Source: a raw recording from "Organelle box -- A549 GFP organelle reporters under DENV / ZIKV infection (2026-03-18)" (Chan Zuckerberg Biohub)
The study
Live A549 human lung adenocarcinoma cells, each well carrying one GFP-tagged organelle marker, were imaged in 3D every 6 h on a spinning-disk confocal, either uninfected or infected with dengue or Zika virus.

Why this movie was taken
It is one field of a systematic collection for comparing organelles across conditions, not chosen for what it shows. It comes from Zika well D5 (8 fields with this marker; fields may overlap and are not independent replicates). Left: GFP-tagged ATP1B3, a plasma-membrane marker, as a maximum projection that may not span the full cell depth; shown at gamma 0.7 with fixed contrast, and the brightest parts can saturate. Right: label-free phase of the same field, one plane, reconstructed from brightfield. Four frames, at 0, 6, 12 and 18 h after the first; 0.353 µm per pixel. Filming began a few hours after virus was added; exact delay and dose are not given. No channel reports which cells are infected. Cells can move, divide or detach unseen between frames. Bleaching, drift and focus are not corrected.

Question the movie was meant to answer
Do the distribution and brightness of ATP1B3, and the cells' shape, number and appearance in phase, change over 18 h in a Zika-infected well, and if so, how?

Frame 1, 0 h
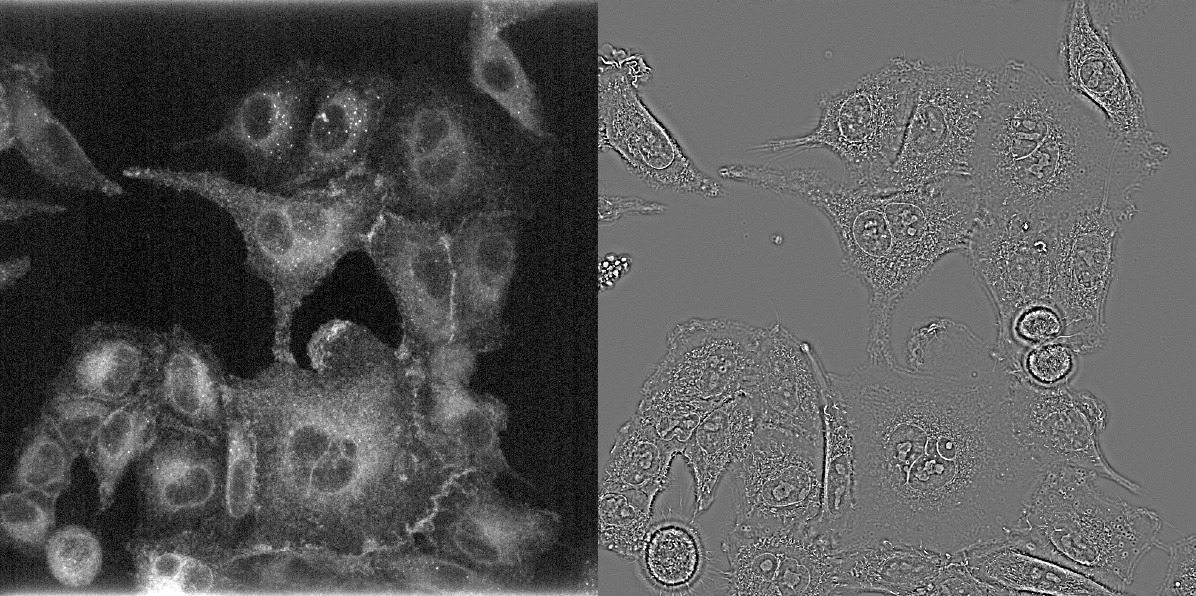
These A549 lung epithelial cells carry GFP on ATP1B3, the β3 subunit of the Na⁺/K⁺-ATPase. β subunits normally pair with the catalytic α subunit in the ER, which allows the pump to mature through the Golgi and reach the plasma membrane, where it exports sodium and imports potassium. Zika virus enters by endocytosis and replicates on remodelled ER membranes, so infection could disturb the pump's synthesis, its trafficking or the cell's survival. Nothing here identifies which cells are infected.

At this early stage most cells are spread and attached, in islands with open space between them. ATP1B3 marks cell–cell borders, where apposed or folded membranes add signal, and a ruffled leading edge on the very large cell. It also forms rims around nuclei and a perinuclear haze, probably pump subunits in the ER and Golgi, while puncta in two upper cells may be endosomes or lysosomes. The large cell has a multilobed or multiple nucleus, and a neighbour above appears binucleate; A549 cultures often contain such cells, so this is not evidence of infection. A touching pair and a single cell have rounded up, which could mean division or early detachment. Widespread cytopathic damage is not evident, giving a baseline for later change.

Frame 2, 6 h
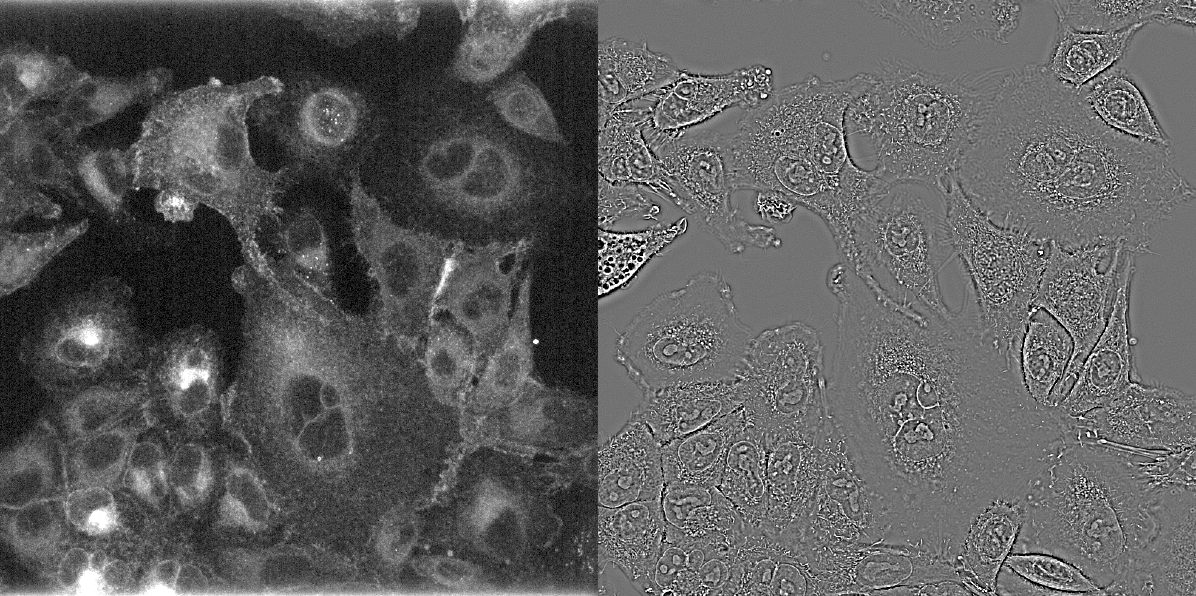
Several cells, mostly in the lower-left island, now concentrate ATP1B3 in an intense patch against one side of the nucleus. Two of them already held a broader, weaker pool there at 0 h, so an existing ER or Golgi pool has probably filled and tightened; the three brightest patches are saturated, so the size of the rise is a minimum. In one cell the patch sits in a nuclear indentation. In other work Zika draws the ER into perinuclear replication compartments (PMC10754076), which lie on one side of the nucleus in most infected A549 cells by 24 h (PMC13288479). Pump subunits held in such a compartment would give this pattern, but a full Golgi or increased synthesis would too. Uninfected wells also contain cells with bright juxtanuclear ATP1B3, usually in broader pools, so a patch alone does not show infection.

Most neighbours keep diffuse, border and nuclear-rim signal, so the response is cell-to-cell uneven. Across the field, signal rises mainly because cells cover more of it; signal per covered area has hardly changed. The rounded cells have gone from their positions; small attached cells near the former pair favour division and respreading over death, though unseen movement is possible. The giant cell remains spread without a compact patch, and cells have moved into the upper-left gap. One vacuole-filled cell at the left edge may be stressed, but similar droplet-packed cells occur in uninfected wells, and general cell loss is not evident.

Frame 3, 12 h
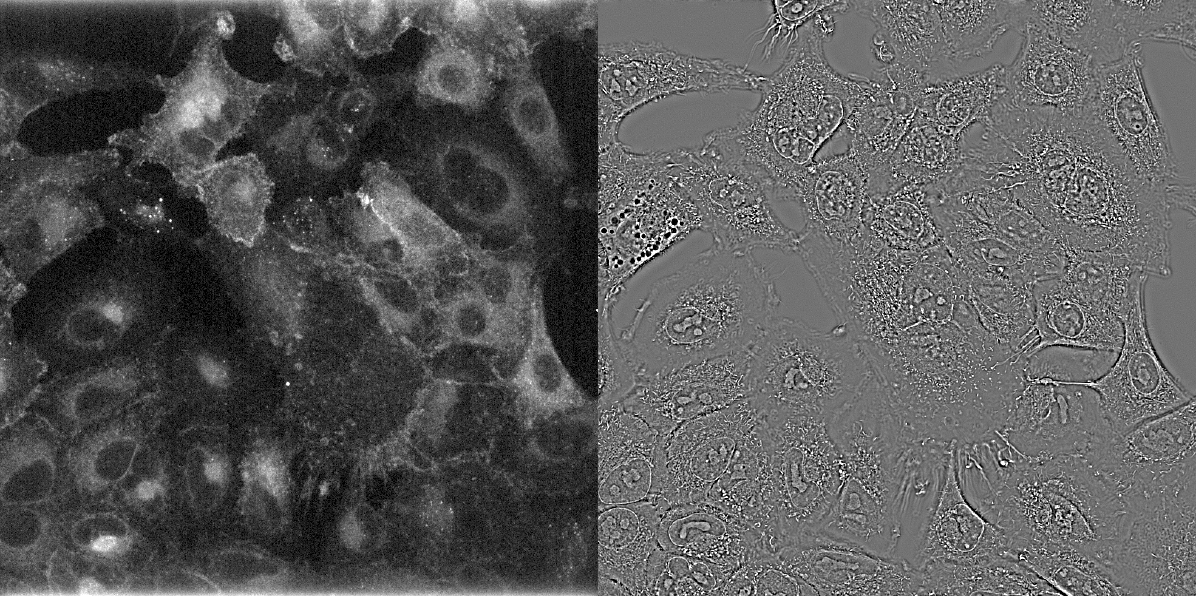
ATP1B3 has begun to fall across the culture: signal per covered area is about a fifth lower than at 6 h. The lower-left cells keep pump beside the nucleus, but the three brightest patches have lost between about a quarter and two-thirds of their intensity, while more neighbours now show moderate ones. Uninfected wells imaged on the same schedule lose little or none over this interval, which argues against bleaching, and upper cells here stay bright, one of them gaining a perinuclear accumulation. Retained pump may be moving out or being degraded, its synthesis may be falling (Zika partly suppresses host translation in A549 cells by 24 h, PMC8265652), or flatter cells may hold less signal in depth.

The monolayer is still living and motile. Cells have spread into the gaps, more fill the upper centre, and ruffled edges there carry ATP1B3, so pump is still present at the surface. The giant cell no longer shows a nuclear rim or perinuclear haze in the marker, yet phase shows a large nucleus with several nucleoli in granular cytoplasm about 40 µm from its earlier place. If this is the same cell, it has moved and lost pump signal rather than collapsed, and fibres at the lower border of its territory fit retraction as it moved. The vacuolated left-edge cell remains attached and spread, so vacuolation has not yet killed it.

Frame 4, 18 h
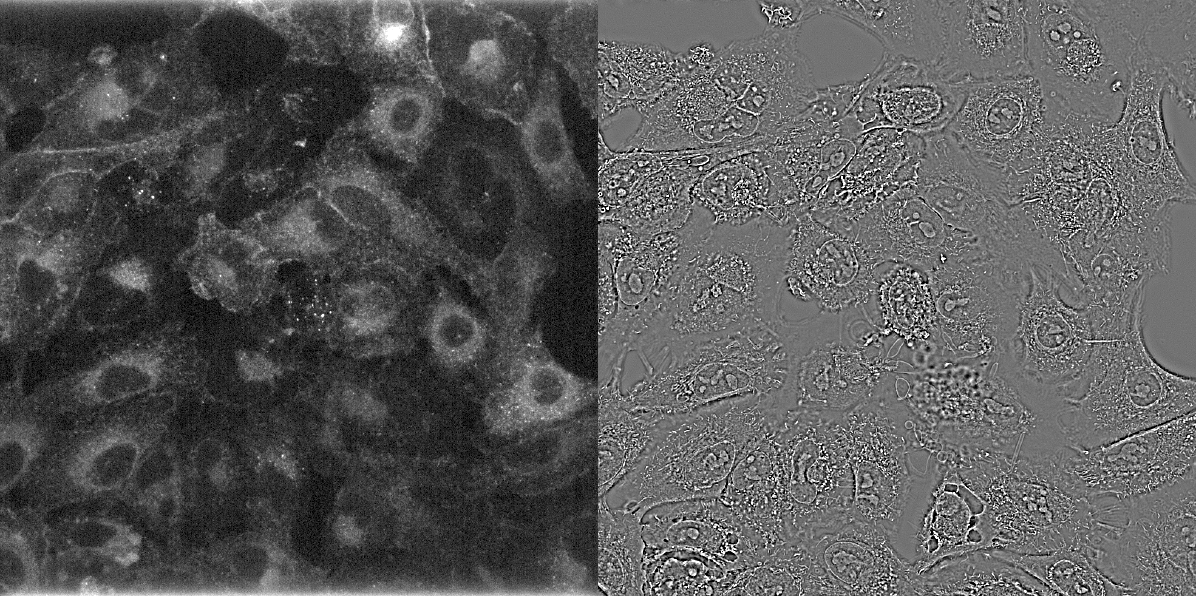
ATP1B3 keeps falling while the first clear cell injury appears, although most cells remain attached. Signal per covered area is now about a quarter to a third below the 0 h level, whereas it held or rose in uninfected wells over the same 18 h, so bleaching is an unlikely cause; reduced synthesis, degradation or thinner cells remain possible. The bright upper-left binucleate cell has probably shifted left and dimmed, and central borders and ruffles are weaker. Loss is uneven: a cell at the top has an intense juxtanuclear accumulation and another strong border signal lies nearby, and compact patches persist in several left-hand cells, so a probable ER or Golgi pool outlasts much of the surrounding signal.

In the centre, a contracted, granular cell retains ATP1B3 mainly in puncta, probably endosomes or lysosomes. Below it, part of the giant cell's former territory holds a granular, blebbed mass, possibly that cell collapsing or debris above a neighbour. A cell near the bottom has gained clear compartments roughly 4–9 µm across around its nucleus, and smaller ones have opened in a cell at the lower left. Large vacuoles also appear at this time in two other fields of the Zika well but not in the uninfected fields, where only small droplets occur. This fits early Zika cytopathic effect, which in A549 cells can begin around 24 h after infection (PMC9431523), though no single cell is proven infected. The vacuolated left-edge cell is no longer identifiable, so its fate is unknown.

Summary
A549 cells assemble ATP1B3 with the pump's catalytic subunit in the ER and send it through the Golgi to the plasma membrane, where the pump maintains sodium and potassium gradients. Zika remodels the ER, so infection could disturb this supply.

At 0 h, ATP1B3 marked borders, a ruffled edge and a perinuclear haze in mostly healthy, spread cells. By 6 h, several lower-left cells held intense juxtanuclear patches, probably ER or Golgi pools. At 12 h the brightest of these had dimmed while more neighbours held moderate ones, and overall signal began to fall, although upper cells stayed bright with marker-rich ruffles. Cells filled the gaps between 0 and 12 h by migration, division or both. By 18 h signal per covered area was about a quarter to a third below its starting level, yet a cell at the top had an intense patch. A few cells were contracted, vacuolated or blebbed, but most stayed attached. Infection of any individual cell remains unproven.

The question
Largely answered for this field, and partly for the effect of Zika. ATP1B3 redistributes in some cells into juxtanuclear patches, strongest at 6 h, weaker at 12 h and still present in some cells at 18 h. Signal per covered area is steady from 0 to 6 h, then falls. Two other fields of the Zika well likewise decline after 6 h, whereas three fields from two uninfected wells keep or raise their signal to 18 h. Bleaching is therefore an unlikely cause, but focus, cell flattening and well-to-well differences still prevent equating dimming with protein loss. Phase shows greater coverage and apparently more cells from 0 to 12 h, as cells also spread in the uninfected wells, so this is not a Zika effect. Rounded cells have gone by 6 h. Localized injury and large vacuoles are clearest at 18 h, occur in all three Zika fields and not in the uninfected ones, and come without widespread detachment. The dimming and vacuoles are thus associated with the Zika well. With one Zika well, fields that may overlap and no infection marker, cause is not proven.

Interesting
First, ATP1B3 falls after 6 h in the Zika well while it holds or rises in uninfected wells. In other work Zika cuts A549 protein synthesis by about a third at 24 h (PMC8265652), which could starve the pump supply; degradation or thinner cells could also do it. I am confident of the difference between these fields, not its cause. More wells, full-depth intensity and staining for Zika envelope with surface and total ATP1B3 would test it.

Second, juxtanuclear ATP1B3 rises and fades at different times in different cells. This could be a passing secretory-pathway load or staggered formation of viral ER compartments. Uninfected cells also hold juxtanuclear pools, usually broader, so the patch is not specific to infection. Faster imaging with ER and Golgi markers, then staining for double-stranded RNA in the same cells, would separate these.

Third, two kinds of vacuolated cell should be kept apart. A left-edge cell packed with small droplets at 6 h is still attached at 12 h, and similar cells occur in uninfected wells, so it need not be infected. The large clear compartments that open around nuclei at 18 h are seen only in the Zika fields examined, and Zika causes ER-derived vacuoles in other cell types (PMC7697661). ER, lysosome and lipid markers would identify both.

Fourth, the giant cell with a multilobed or multiple nucleus loses its marker outline by 12 h, when phase still shows a large nucleus nearby, and part of its territory holds a blebbed mass at 18 h. Its identity across the gaps is uncertain. Nuclear labelling, a death dye and frequent tracking would help.

